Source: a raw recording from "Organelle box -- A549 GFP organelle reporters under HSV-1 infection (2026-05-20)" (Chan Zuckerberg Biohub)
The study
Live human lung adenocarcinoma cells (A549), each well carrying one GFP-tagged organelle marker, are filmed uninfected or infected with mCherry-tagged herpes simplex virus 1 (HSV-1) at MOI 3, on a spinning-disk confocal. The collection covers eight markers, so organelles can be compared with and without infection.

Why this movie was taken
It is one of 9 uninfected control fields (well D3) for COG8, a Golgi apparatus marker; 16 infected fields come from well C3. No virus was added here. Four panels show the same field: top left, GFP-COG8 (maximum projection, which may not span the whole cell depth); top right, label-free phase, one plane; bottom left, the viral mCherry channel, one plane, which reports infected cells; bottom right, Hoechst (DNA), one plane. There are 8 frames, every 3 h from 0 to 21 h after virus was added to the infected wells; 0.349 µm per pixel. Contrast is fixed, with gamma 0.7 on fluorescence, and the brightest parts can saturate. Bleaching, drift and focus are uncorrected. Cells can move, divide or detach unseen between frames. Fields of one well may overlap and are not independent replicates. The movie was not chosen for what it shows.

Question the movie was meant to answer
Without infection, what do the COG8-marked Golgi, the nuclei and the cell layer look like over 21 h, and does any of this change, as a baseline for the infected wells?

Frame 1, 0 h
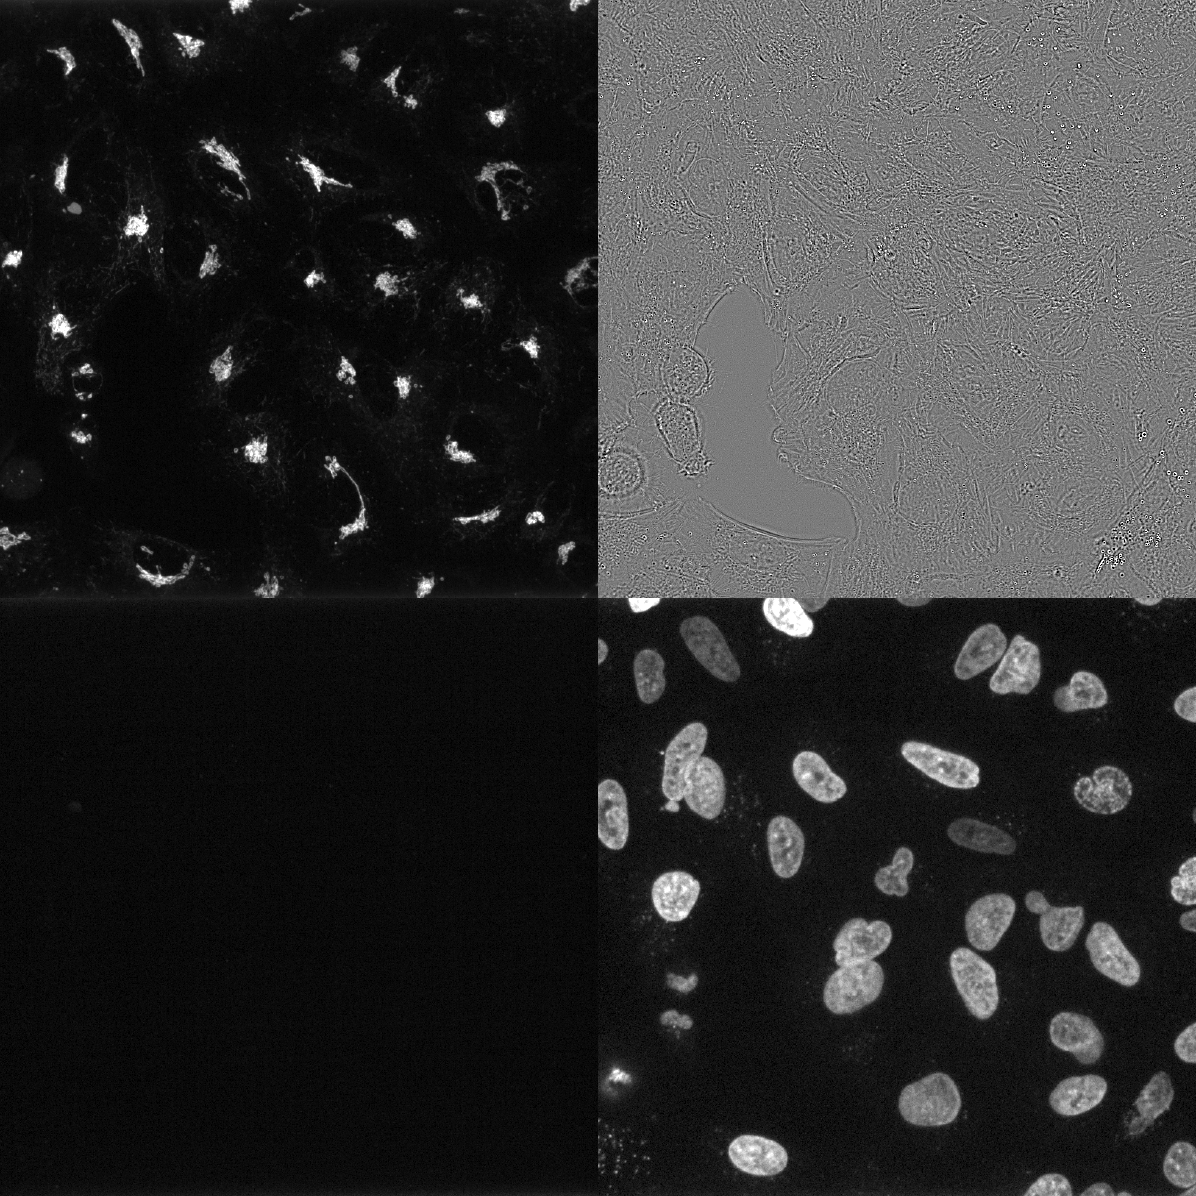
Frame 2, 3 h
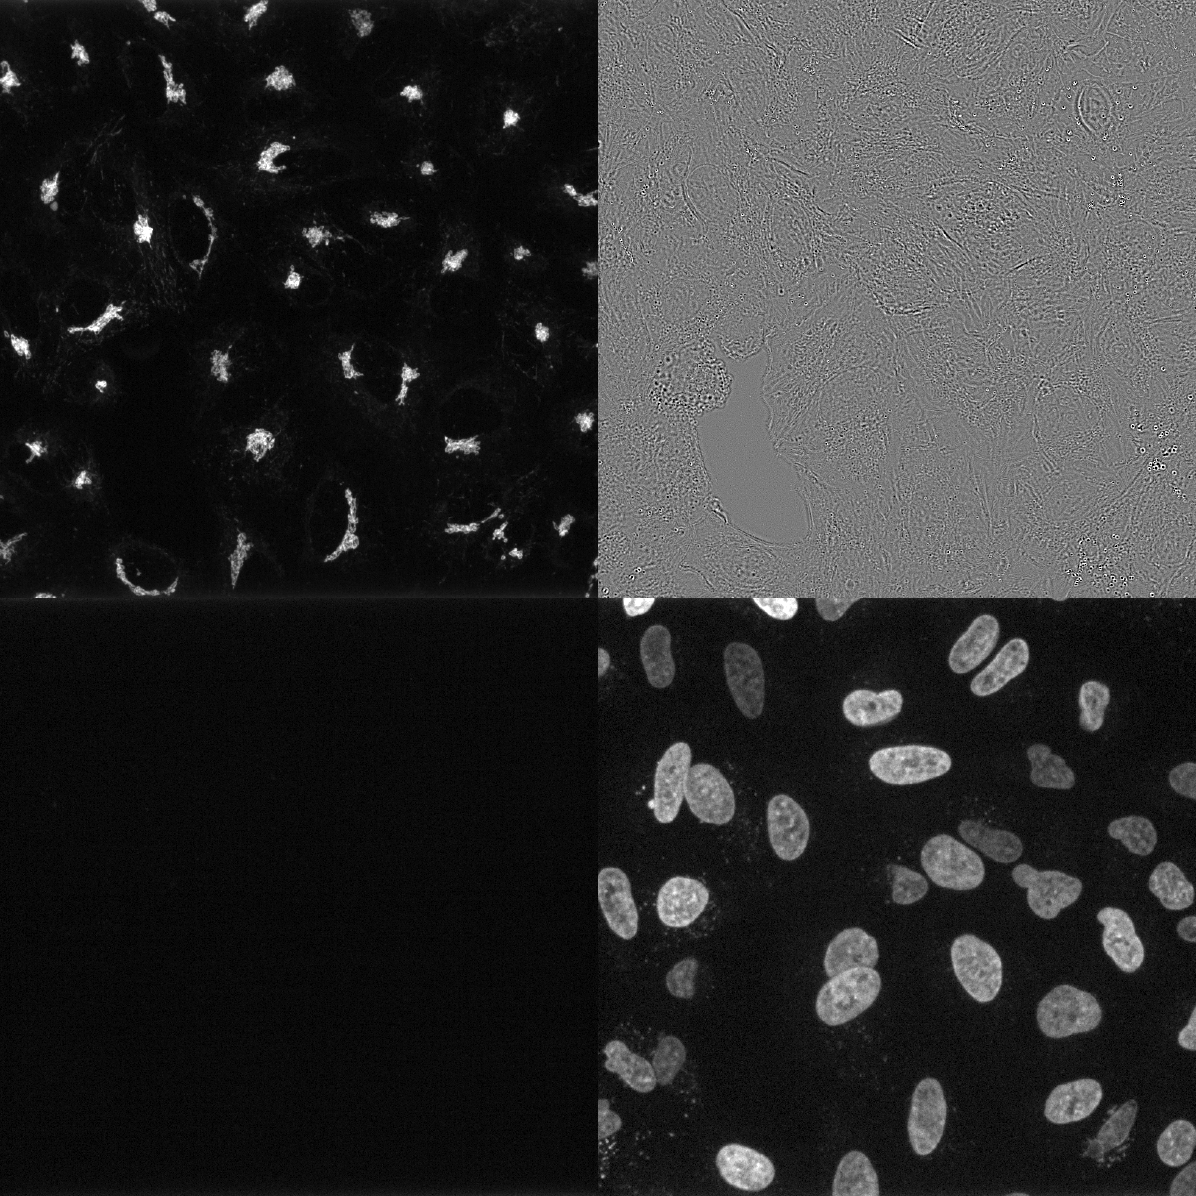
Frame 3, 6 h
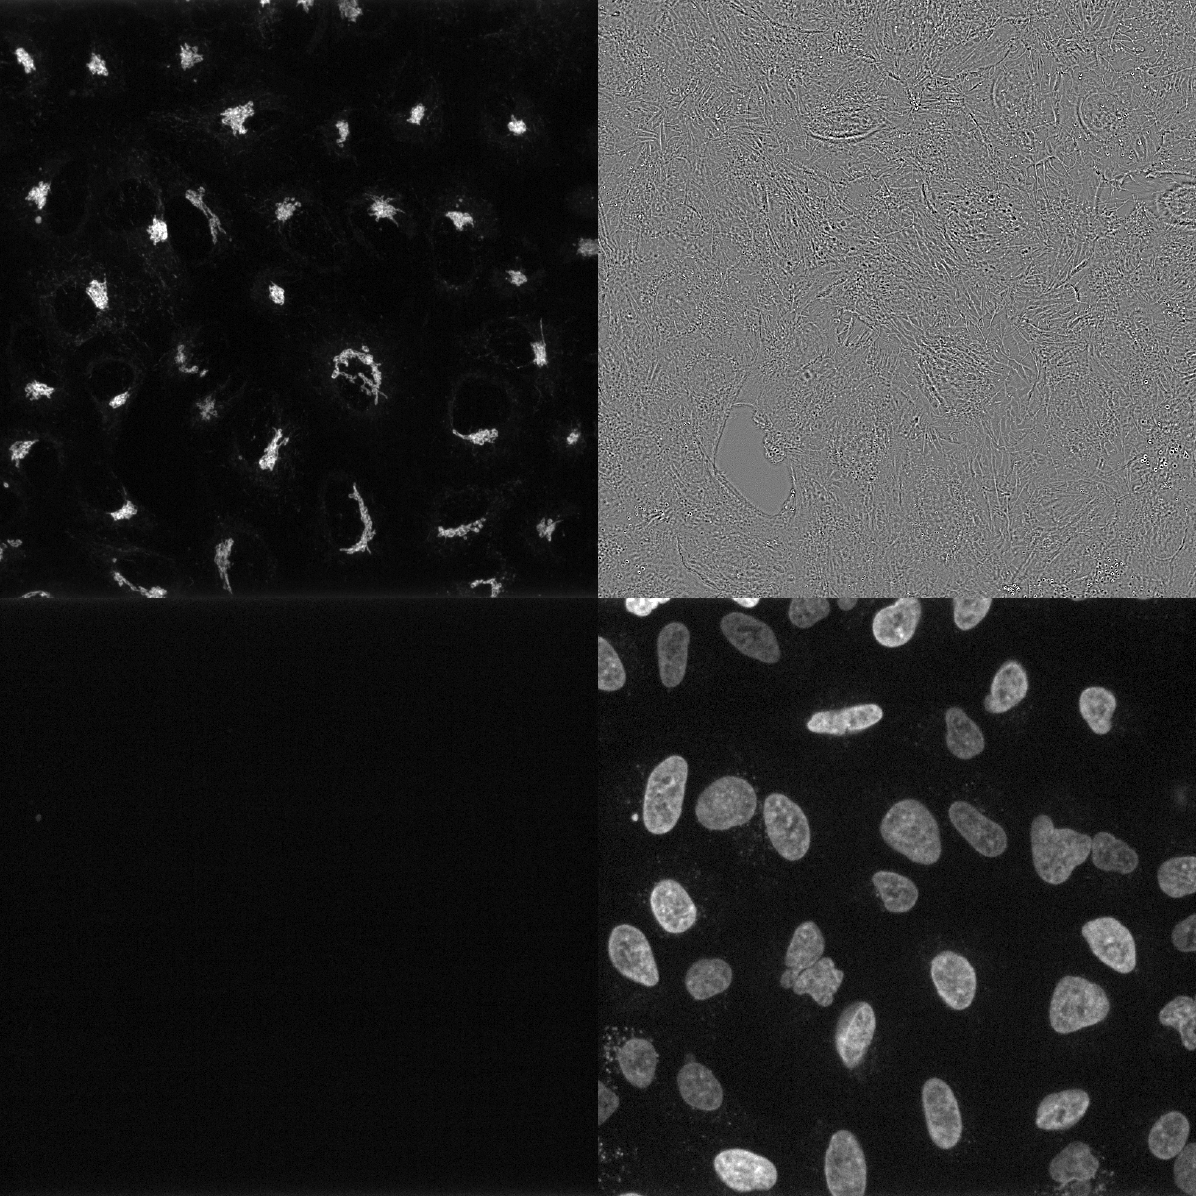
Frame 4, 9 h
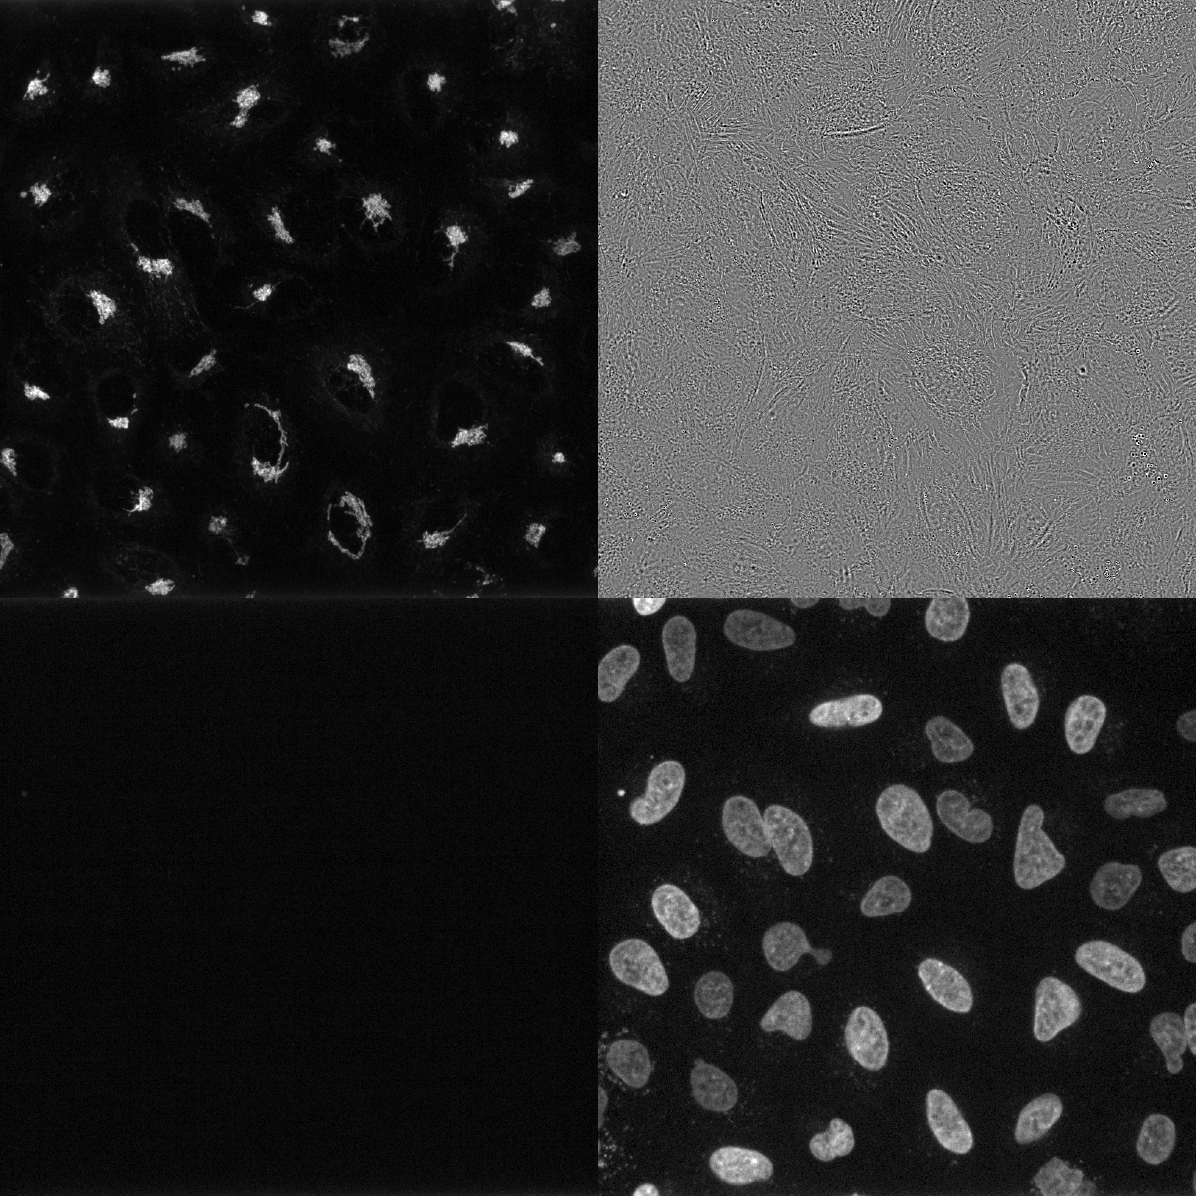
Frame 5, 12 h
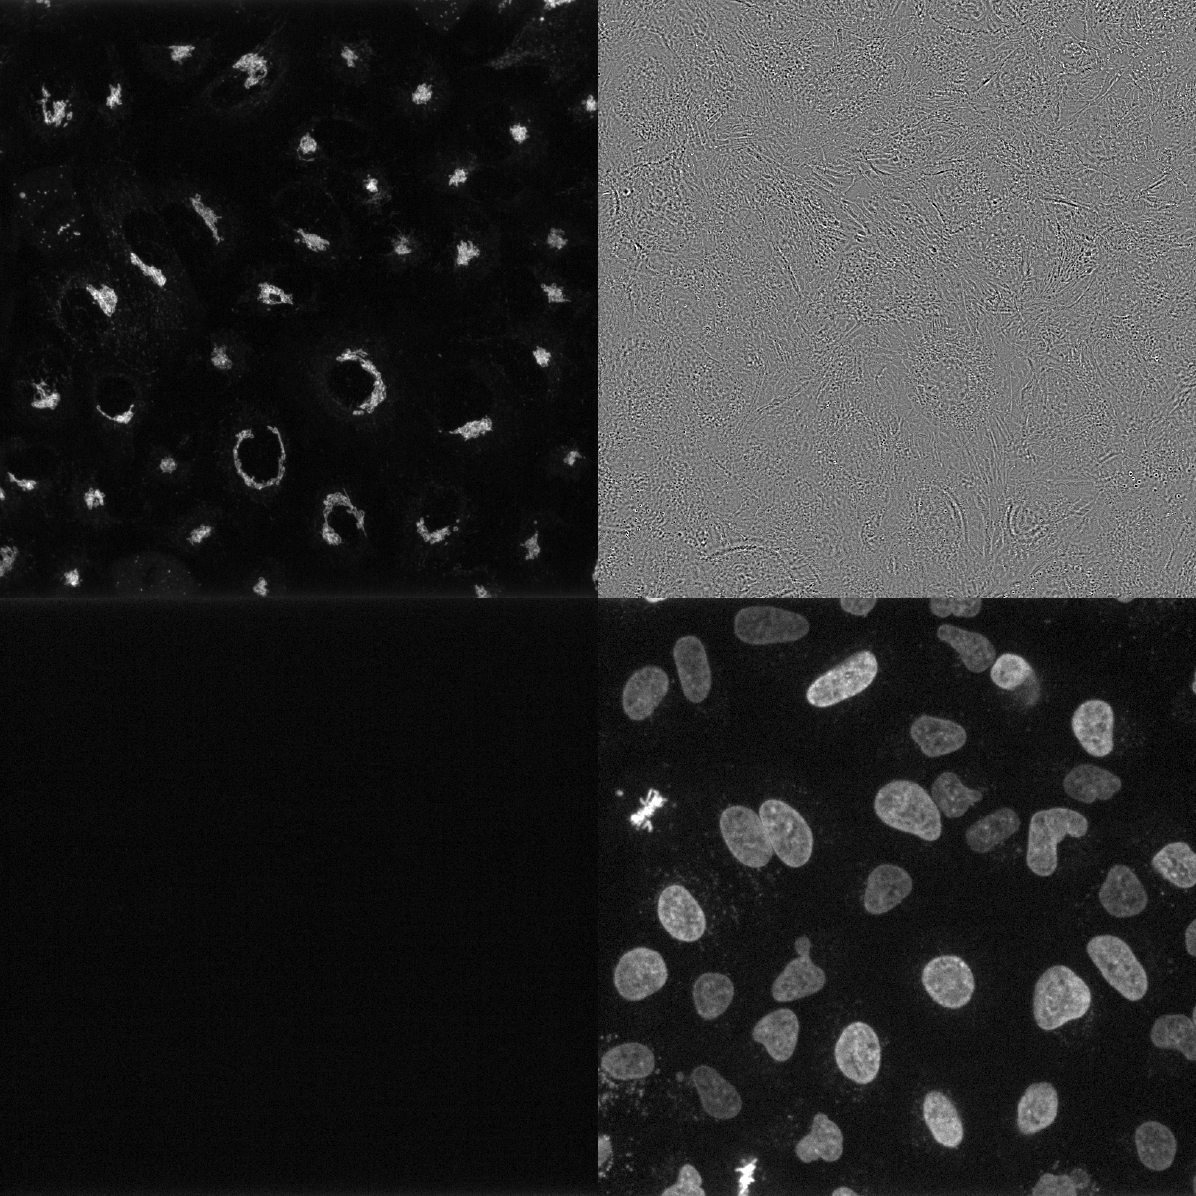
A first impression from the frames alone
Extranuclear Hoechst puncta accumulate while nuclear Hoechst fades. Cytoplasmic dots spread across the layer, with roughly a threefold rise reported in the summary, while nuclei dim by about 40%. Bleaching alone would dim both. Candidates are dye transferred to lysosomes, mitochondrial nucleoids, lysosomal autofluorescence, dye-binding debris or mycoplasma. The summary found a similar rise in two other controls but not in two infected fields, which might reflect altered uptake, trafficking or mtDNA; HSV-1 is known to degrade mtDNA.

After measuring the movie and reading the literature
Cytoplasmic Hoechst dots build up in control cells
In 3 of 3 uninfected fields from one well, faint DNA-dye dots outside the nucleus become about three to five times denser over 21 hours while nuclei dim by about a third, but what the dots are is untested and the dimming probably has a separate, ordinary cause.

Not testable here, and needed for any cause: an unstained well, lysosome and mtDNA markers, mycoplasma PCR and the dye history. What follows separates what is seen from what is inferred.

Seen: in 3 of 3 uninfected fields of one well, Hoechst-channel dots outside nuclei become denser over 21 h: 6.1 to 29.0, 8.4 to 37.8 and 8.7 to 25.0 per 1000 µm2. The net rise after subtracting inverted-image counts is 2.8-3.7-fold, although those false counts rise too. Per nucleus the rise is clear in two fields and small in the third (10.0 to 11.2), so crowding contributes. Tracked nuclei gained dots in 7 of 7 pooled steps, the first two within error. A few cells were already full of dots at 0 h, in controls and infected fields.

Seen: nuclei dim by 31-38%, while summed nuclear Hoechst per field ends at 100-117% of its start as nuclei increase 1.6-2.3-fold. Tracked similar-sized nuclei keep 83% of integrated signal but only 73% of mean intensity. I infer a nearly fixed dye signal spread by nuclear growth and division, with some bleaching or efflux. Division alone is not enough, and infected fields lose 37-68% of nuclear signal without more nuclei. Dots carry only about 2% of nuclear signal, so transfer into them cannot explain the fading unless much lies outside the plane.

Inferred: the dots are most likely endolysosome-like granules. They lie near nuclei and differ greatly between neighbours. At 0 h they glow weakly in the mCherry channel of uninfected cells while brighter nuclei do not, suggesting autofluorescence. But this signal is tiny, absent in a small set of infected-field dots, and fades by 21 h, so the dots that accumulate later may differ. Nucleoids and mycoplasma remain open.

Infection: 3 of 3 infected fields also gain dots until 9-12 h, then level or fall. They never become crowded, and there is one well per condition, so neither altered trafficking nor published mtDNA loss is tested.

Processing: Hoechst is one plane, so projection did not create the dots; resizing, 8-bit gamma coding, focus and taller crowded cells could change how many are detected. Three-hour gaps prevent true lineage tracking, and GFP overlap compares a projection with a plane.

No paper accompanies the record. The nearest opened work is limiting Hoechst in long live imaging, with ambiguous extranuclear Hoechst spots and lysosomal drug trapping. Ten searches did not find this time course. It is mainly a caution for using Hoechst brightness as a baseline.

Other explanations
Dye transfer from nuclei to dots as the cause of fading: against, dots hold about 2% of nuclear signal in this plane and the field total is kept; as a minor feed for dots, untested. About 5% as main cause. Free dye in acid lysosomes alone: Hoechst is dimmer at acid pH; about 15%. Mitochondrial nucleoids: for, many small, widely spread late dots and little red signal in late dots; against, a few cells packed with dots beside cells with almost none. About 20%. mtDNA loss explaining infected fields: infected dots rise for 9-12 h, while TFAM falls from 8-10 h in another cell type; these times overlap too much to exclude it; about 5%. Mycoplasma: clustering in particular cells speaks against; about 5%, PCR needed. Noise, haze or focus: noise 2.41->2.66 and inverted counts rise; contributes, not sufficient in D3_8. Crowding making taller cells, hence more cytoplasm per area in one plane: plausible contributor, but local density within fields did not consistently predict dots. Engulfed debris: untested.

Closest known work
Nearest opened: PMC11468280 (passages), Hoechst live imaging for up to 5 days; dye per cell limits how long nuclei remain countable. Same: limited dye in growing cultures. Different: no cytoplasmic dots in passages read, other cells. PMC12270630 (passages): extranuclear Hoechst spots may be mycoplasma or host cytoplasmic DNA; same ambiguity, no time course. PMC4359223 (passages): weak-base drugs enter lysosomes and raise lysosome number, A549 included; not Hoechst as cargo. PMC7674423 (passages): Hoechst is basic, membrane-binding, dimmer at acid pH; bacteria and liposomes. PMC6123973 and PMC3599614, opened in passages: live Hoechst; no puncta in passages read. PMC4463621 (passages): nucleoids seen with DNA dyes. PMC13585023 (passages): HSV-1 mtDNA/TFAM loss, not Hoechst dots. PMC8609356 (passages): HSV-1 and mitochondria; little relevant. PMC5590147: abstract only. Left as new: only this time course in A549 controls, of unknown identity.

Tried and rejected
Low spot threshold: noise-dominated. Phase at dots: no consistent signal, planes may differ. Dot density against neighbour distance or nuclear Hoechst: signs change between frames and fields. COG8 overlap: dots are not centred on GFP overall (z -3.5 to +1.7), but the brightest dots in D3_8 show slight GFP excess (10.5+-4.2 at 0 h, 5.5+-1.8 at 21 h), so overlap or shared autofluorescence there is not excluded; GFP is a projection and Hoechst one plane. A separate red-emitting early population: not established, both dot-rich and dot-poor cells lose red. Division alone as cause of fading: rejected after the tracked nuclei dimmed 27%. A check failed and was rerun as 32. Not runnable here: unstained control, LAMP1 wells, mtDNA stain, PCR.

